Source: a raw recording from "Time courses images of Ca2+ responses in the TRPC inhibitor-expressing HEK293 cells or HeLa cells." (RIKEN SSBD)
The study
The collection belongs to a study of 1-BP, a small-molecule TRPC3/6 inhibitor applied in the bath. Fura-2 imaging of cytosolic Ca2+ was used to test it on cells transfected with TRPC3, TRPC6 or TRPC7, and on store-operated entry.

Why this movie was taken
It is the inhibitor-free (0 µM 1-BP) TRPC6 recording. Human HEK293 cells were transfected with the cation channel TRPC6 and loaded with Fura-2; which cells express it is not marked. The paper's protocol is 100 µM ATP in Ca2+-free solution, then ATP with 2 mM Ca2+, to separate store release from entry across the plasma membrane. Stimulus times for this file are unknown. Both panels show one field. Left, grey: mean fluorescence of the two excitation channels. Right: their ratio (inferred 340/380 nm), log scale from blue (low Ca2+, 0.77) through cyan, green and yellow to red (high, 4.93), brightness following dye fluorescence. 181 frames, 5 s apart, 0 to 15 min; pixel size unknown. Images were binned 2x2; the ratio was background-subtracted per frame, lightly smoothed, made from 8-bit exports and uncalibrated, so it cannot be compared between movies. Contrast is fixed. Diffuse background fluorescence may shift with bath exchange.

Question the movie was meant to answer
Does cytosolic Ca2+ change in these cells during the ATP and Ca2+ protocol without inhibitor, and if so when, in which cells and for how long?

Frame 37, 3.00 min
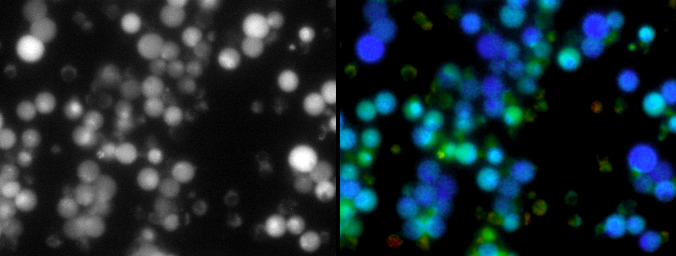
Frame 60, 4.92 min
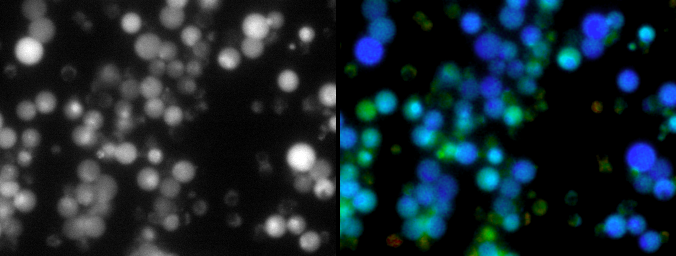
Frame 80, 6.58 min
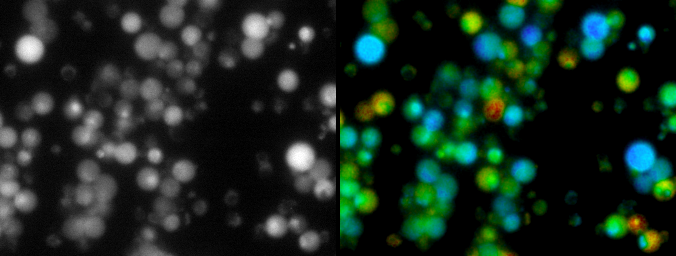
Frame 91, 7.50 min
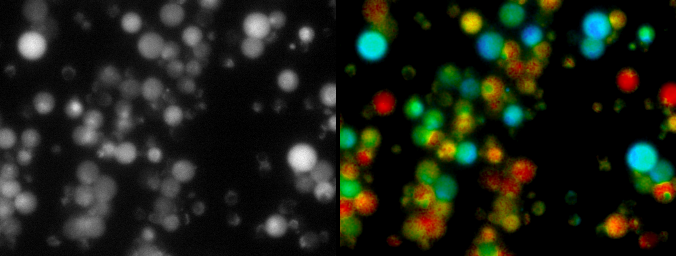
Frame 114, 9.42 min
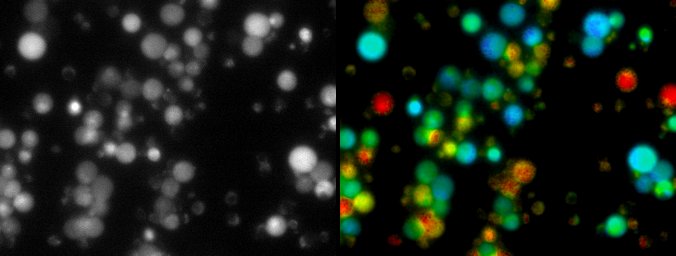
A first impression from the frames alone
Several cells that fire out of step rise little in the synchronised surge. Seen: the lower-right central cell peaks near 2.5 and 3.75 min, falls while its neighbours creep upward, and stays low through the surge although an adjacent cell reaches a very high ratio and loses its dye. The bright chain cell and the dimmer central cell, both raised near 2 to 2.5 min, are also among the low cells at 7.50 min; the top-edge cell rises only modestly. The upper-group cell stays low at 6.83 to 8.5 min, then rises alone near 10 to 11 min. Exceptions exist: the early upper-left cell and the left cell of the left pair rise strongly, though the latter leaks. Inference: spontaneous IP3-type firing and surge entry may mark different cell states, such as low TRPC6, partly emptied stores, receptor desensitisation or stronger Ca2+ extrusion. The notes list these cells separately but do not link the two behaviours.

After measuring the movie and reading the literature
Early-firing cells rise less: suggestive, not established
In one dish, 5 of 8 intact cells that had a brief calcium pulse early on rose little in the later shared surge, against 13 of 48 cells that had stayed quiet, but four of those five cells are the ones that suggested the idea, so the link is not established.

The idea is that a HEK293 cell firing a Ca2+ pulse ahead of the main response is in a state that blunts that response. Two results go against it. When the four cells that suggested it are set aside, the four other intact early cells match 48 quiet cells (p=0.77), although power is only 28%. And late lone rises do not mark low cells: five of 27 eligible cells fired late, two of them after strong surges (p=0.52).

The named cells are nonetheless as described. A12, A26, A53 and A32 pulsed between 2 and 4 min and then reached only 1.26-1.53; A23 stayed at 1.11 and rose alone at 10.9 min. Among 56 intact cells, 5 of 8 early firers were low against 13 of 48 quiet ones (Fisher p=0.095; median peak 1.74 vs 3.51, Mann-Whitney p=0.048). Adjusting for resting ratio, brightness, position and size gives p=0.006, and automatic segmentation gives p=0.042. These p values are nominal. A40, with the largest early pulse, surged to 4.11, and 13 of the 18 low cells never fired early. One cell that I had first counted as an exception, A59, had burst or leaked during its early pulse and is now excluded.

The pulses are not simply out of step. Nine of nine larger peaks, leaving out A59, fall at 2.1-2.5 or 3.7-4.0 min. That is tight against a wide null (p<0.001) but weaker against a narrow one (p=0.02). A bath exchange at 1.08 min precedes the first burst and a slight background dip at 3.17 min falls near the second, but one pulse starts before the dip and two cells were already raised at the start. A fluid trigger is inference.

The siblings neither confirm nor refute the link: 0 of 98 cells fired in the matching window. At their ATP step 48 of 51 and 41 of 47 cells respond; here 3 of 52 do at the matching time. The surge here has a half-rise of 10 s against 75 s for Ca2+ add-back in both siblings. It may therefore combine ATP-evoked release with entry (inferred), and is a poor measure of TRPC6 entry alone.

The source paper, PMC9266111, describes averages only. PMC5199124 already shows heterogeneous ATP responses modelled as cell states. What remains new is an unestablished association in one movie. Low TRPC6, emptied stores and desensitised receptors are all untested. Replicate recordings with tagged TRPC6, store measurement and logged solution changes are needed.

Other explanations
(1) Early firers are a low-entry state, such as little TRPC6 with working stores (about 22%). For: A12, A26, A32, A53 barely surge; in siblings brief release goes with small entry. Against: A40 and A24b surge strongly; the sibling relation concerns responses to ATP. Needed and not possible here: tagged TRPC6.

(2) The early pulse partly empties stores or desensitises receptors (about 13%). For: most pulses follow the exchange at 1.08 min, probably to Ca2+-free solution; the ratio of five debris objects falls from about 2.4 to 1.7 by 6.5 min and then rises (reading this as external Ca2+ is inferred). Against: no inverse relation with pulse size, A40. Needed and not possible here: thapsigargin or ionomycin for store content, repeated ATP.

(3) Selection of striking cells or overlap explains all of it (about 10%). For: held-out p=0.77. Against: the pulses themselves are clear and robust to ROI position.

Trigger of the pulses, a separate question: first-burst onsets at 1.2-1.8 min follow the 1.08 min exchange; second-burst onsets (2.7-3.25 min without A59) lie around a one-frame background dip at 3.17 min. Against a fluid trigger: A32 starts before that dip, A12 and A32 were raised at 0 min, siblings do not fire after their own exchange at about 1 min (0 of 98).

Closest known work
PMC5199124 (opened in part) is nearest: single-cell Ca2+ responses to ATP are highly heterogeneous and were modelled as distinct cell states. Same: pre-existing differences between cells go with different ATP responses. Differs: not TRPC6-transfected HEK293; the passages read use one basal level plus features after ATP, so earlier firing is not tested. What is left as new is only the possible tie between early pulses and a smaller surge in TRPC6-transfected cells, unestablished.

PMC12341962 (opened in part): diverse oscillation shapes in stimulated STIM1/2-knockout HEK293 cells. Differs: no TRPC6, no link to a later surge in the passages read.

PMC9266111 (source, opened in part): same experiment, averages only.

PMC7774774 (not opened, abstract): Ca2+ spiking and prolactin expression in pituitary cells; different cell and outcome.

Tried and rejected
Drift and saturation as cause: rejected. A field-wide ratio artefact as cause of the pulses: rejected, since debris only falls smoothly and neighbours stay flat. Instrumental compression as cause of the upward creep: not supported (slope 0.39 in cells, 0.98 in only 5 debris objects); the creep remains unexplained. Resting ratio or brightness as confound: no correlation with surge (rho 0.17, -0.02). Dye loss: my first filter missed A59, which leaked early; excluded after checking. Cell size: added to the adjusted test.

COULD THE PROCESSING MAKE IT? The ratio is from 8-bit exports, 2x2 binned, smoothed and read back from colour. The scale ends at 4.93, and 8 ROIs reach it during the surge while 1 sits on the floor before it, so the highest surges are cut short; this does not make early cells low. Widefield overlap can mix neighbours and soften contrasts. Pulses of 40-85 s span many frames and are not pairing errors. No raw two-channel data were available to me, so per-frame background subtraction could not be redone; it is a remaining limit, mostly for dim cells such as A40 and A53.

NOT RUN, impossible here: tagged TRPC6, store content, logged solution changes, replicate TRPC6 movies, scoring by a person blind to the claim.

